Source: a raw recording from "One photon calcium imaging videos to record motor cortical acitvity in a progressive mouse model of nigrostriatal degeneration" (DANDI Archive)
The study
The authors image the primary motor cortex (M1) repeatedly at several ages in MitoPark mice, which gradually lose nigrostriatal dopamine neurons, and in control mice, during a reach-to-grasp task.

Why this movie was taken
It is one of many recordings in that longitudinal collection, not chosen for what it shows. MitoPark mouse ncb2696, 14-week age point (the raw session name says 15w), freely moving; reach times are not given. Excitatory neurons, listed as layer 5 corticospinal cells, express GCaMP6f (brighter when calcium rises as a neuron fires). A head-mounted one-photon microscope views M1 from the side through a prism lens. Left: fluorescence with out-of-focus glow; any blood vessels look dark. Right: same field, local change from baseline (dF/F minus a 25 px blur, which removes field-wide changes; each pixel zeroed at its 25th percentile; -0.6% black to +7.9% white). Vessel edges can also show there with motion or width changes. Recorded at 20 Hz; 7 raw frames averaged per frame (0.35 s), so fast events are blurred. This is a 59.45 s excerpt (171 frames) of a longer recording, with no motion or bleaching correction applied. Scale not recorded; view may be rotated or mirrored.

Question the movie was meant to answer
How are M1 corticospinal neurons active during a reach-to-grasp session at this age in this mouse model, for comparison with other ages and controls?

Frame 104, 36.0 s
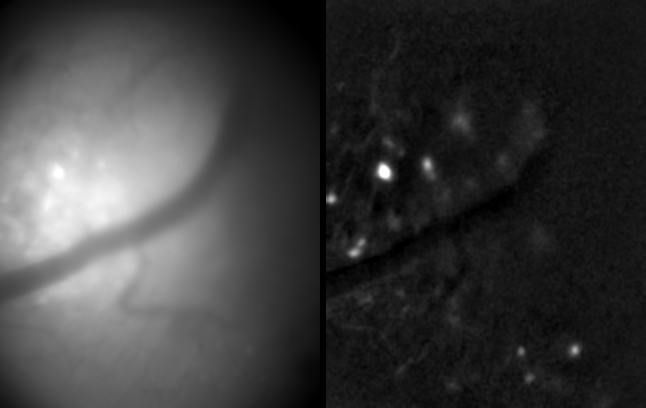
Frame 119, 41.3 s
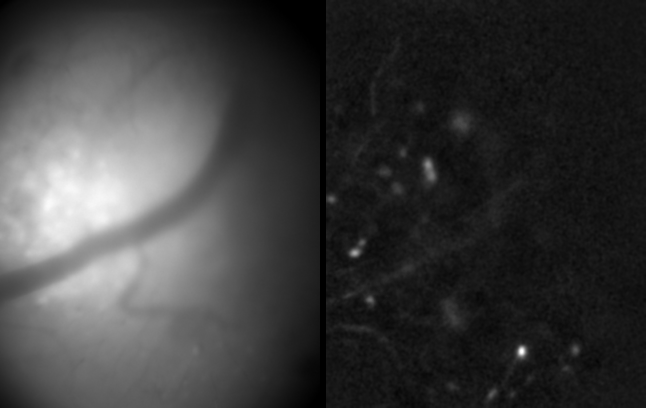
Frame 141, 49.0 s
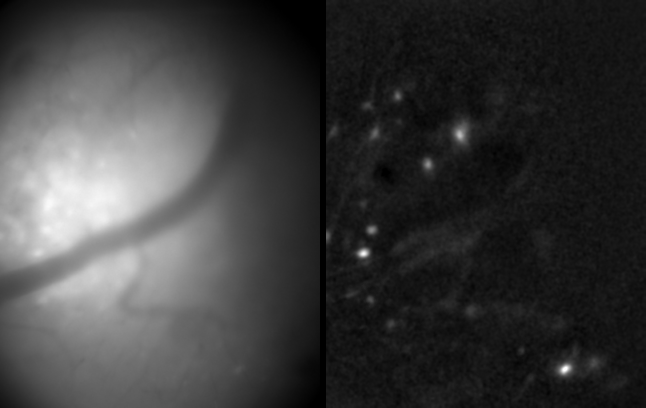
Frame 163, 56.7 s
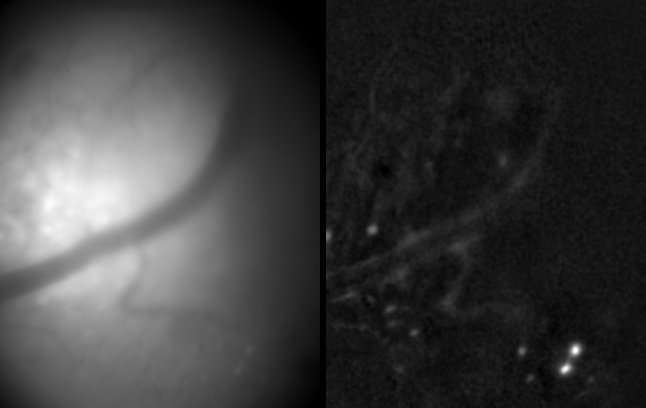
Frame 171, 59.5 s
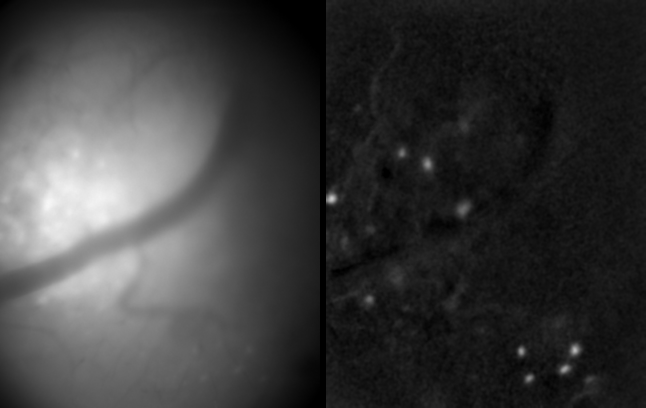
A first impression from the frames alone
Dominant neuron switches from repeated firing to a soma-sized dark spot lasting over 13 s. Seen: the soma holds the display ceiling from about 32.9 to 37 s, decays, and from about 46 s is a sharp dark spot that stays dark to the end, while the paired source nearby still fires. Earlier lulls did not leave such a stable hole. Known: GCaMP6f can only report a fall if the resting or tonic signal drops. Inference: the cell may have been spiking tonically even in its earlier lulls and then fallen silent, through an after-hyperpolarisation, loss of input or a local state change. The percentile baseline, blur subtraction and uncorrected bleaching could exaggerate the darkness, and a small sideways shift of a bright soma could mimic it.

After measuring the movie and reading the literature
Dark spot is a quiet neuron's ordinary baseline
A very active brain cell's calcium glow fades over about ten seconds to its resting level and stays there; it looks like a dark hole only because the display sets each pixel's zero from the dimmest quarter of the clip.

One large neuron dominates the first 37 s of this M1 clip and then becomes a dark spot to the end. The observation is right: the spot is soma-sized, lies within the cell and is darker than half the black offset for 13.6 s. The image is steady then (shifts at most 0.22 px) and the surround hardly changes, so neither motion nor bleaching explains it.

What could not be tested comes first. There are no spikes and no reach times, and only one minute of the session is here, so why the cell went quiet is unknown. Everything about its silence rests on one cell and one quiet period.

The reading that the cell fired tonically in its earlier lulls and then fell to a deeper silence is not supported. In the unfiltered panel the hole is still a cell about 7.6% brighter than its ring. The earlier lulls lasted 5.2 and 3.2 s before new calcium events; the final fade took 4.9-6.0 s to reach their end levels and about ten to level off. The final fade predicts the end of the first lull to within one unit (138.8 against 139.8), while the second ends lower than predicted (136.3 against 143.3). Implied calcium input is near zero in both. The evidence is not all one way. If each fade has its own time constant, the raw trace puts the lull floor 11 units above the final one (p 0.009); with a shared time constant there is no difference (p 0.58), and the display trace gives the opposite sign. I therefore leave about 5% for the two-level idea.

The darkness comes from the display. Each pixel is zeroed at its 25th percentile in this excerpt, so a quarter of its frames must fall below zero: 42 of 171 here, all consecutive because the quietest time is last. Across six movies, 13 of 211 automatically found spots hold such a hole for 5 s or more. With a 5th-percentile zero none of the 13 does; with the 25th, recomputed, 12 do. A synthetic cell with no tonic signal reproduces the hole and leaves its two lulls hole-free, and cutting the clip at frame 130 turns the real lulls into holes. Holes occur in four of the five other movies, one of them a control. Eight of the 13 follow clear activity; five do not, so decay is not the only lead-in.

The passages read of the source preprint do not analyse such silences. Slow indicator decay carrying into later signal is known, as is suppression of layer 5B firing with behavioural state. What remains is an active neuron that went quiet: ordinary.

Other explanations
(a) Low tonic firing in the earlier lulls, then true silence. For: the separate-tau raw fit puts the lull floor 11 units higher (p 0.009), and the silent floor is 22-25 units below the lull minima. Against: the shared-tau raw fit shows no difference (p 0.58), the display trace has the lull floor lower, not higher, lull 2 ends below the level the final fade predicts, and implied input in the lulls is near zero (1.42±0.88 in lull 1 if tau is 2.3 s). About 6%; which cause (after-hyperpolarisation, lost input, local state) is untestable here.
(b) Motion: at most 0.22 px in the silent phase, and even 1 px is too little. Under 1%.
(c) Bleaching: ring and field change 0.6% or less after frame 64 and the soma contrast is flat from frame 141. Under 1%.
(d) Blur or neighbour halo alone: the unfiltered left panel shows the same fade after ring subtraction. Minor contributor, about 1%.
(e) Cell damage or GCaMP overload: large footprint (16.8 px; most others 8-14 px) and slow fade, but resting fluorescence persists and tau lies within the rough range of other cells. Not testable; about 1-2%.

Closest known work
Nearest opened: PMC8285106 (passages): long indicator decay lets earlier activity contaminate later fluorescence, and GCaMP6f imaging is biased to bursts. Same measurement issue; differs in two-photon visual cortex and does not treat percentile-zero holes. Nothing biological is left as new here; what is left is a note on this display.
PMC13252005 (opened, passages; source preprint): same mice, region and indicator; event rates and ±1 s down-modulation, not multi-second silence of one cell.
PMC4451462 (opened, passages): patch-clamp in awake mouse M1 layer 5B; basal 5.7±0.6 Hz (range 0.0-15.9), firing suppressed in some cells on going from quiet to movement. Shows real falls in firing are ordinary in this layer; differs in using spikes and known behaviour, without parkinsonism.
PMC9699699 (opened, passages): GCaMP overexpression broadens calcium waveforms; bears on rival (e); GCaMP6m and jGCaMP7b, passages mostly in culture.
PMC11212883 (search abstract only): simulated loss of PT5B excitability in parkinsonism; no link to this event shown.

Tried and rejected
Motion and bleaching. My earlier implied-input values (2.05 and 2.4) included the restart frames of the next events and are replaced by; the same holds for the lull 1 matched end of 145.6. My first statement that such holes follow ordinary decays was too wide: 8 of 13 follow a signal above 1% in the preceding 7 s, 5 do not. The soma is brighter than its ring in 12 of 13 holes, not all. Other cells' taus are rough (automatic windows; values of 7-10 s are unreliable). Averaging of 7 frames (0.35 s) cannot create a 2.9 s decay or a 13 s hole; excerpting with the percentile zero can and does create the darkness, since a check changes it by cutting the clip. Not testable: reach alignment, recurrence over 20 minutes, genotype or age effect, spikes.

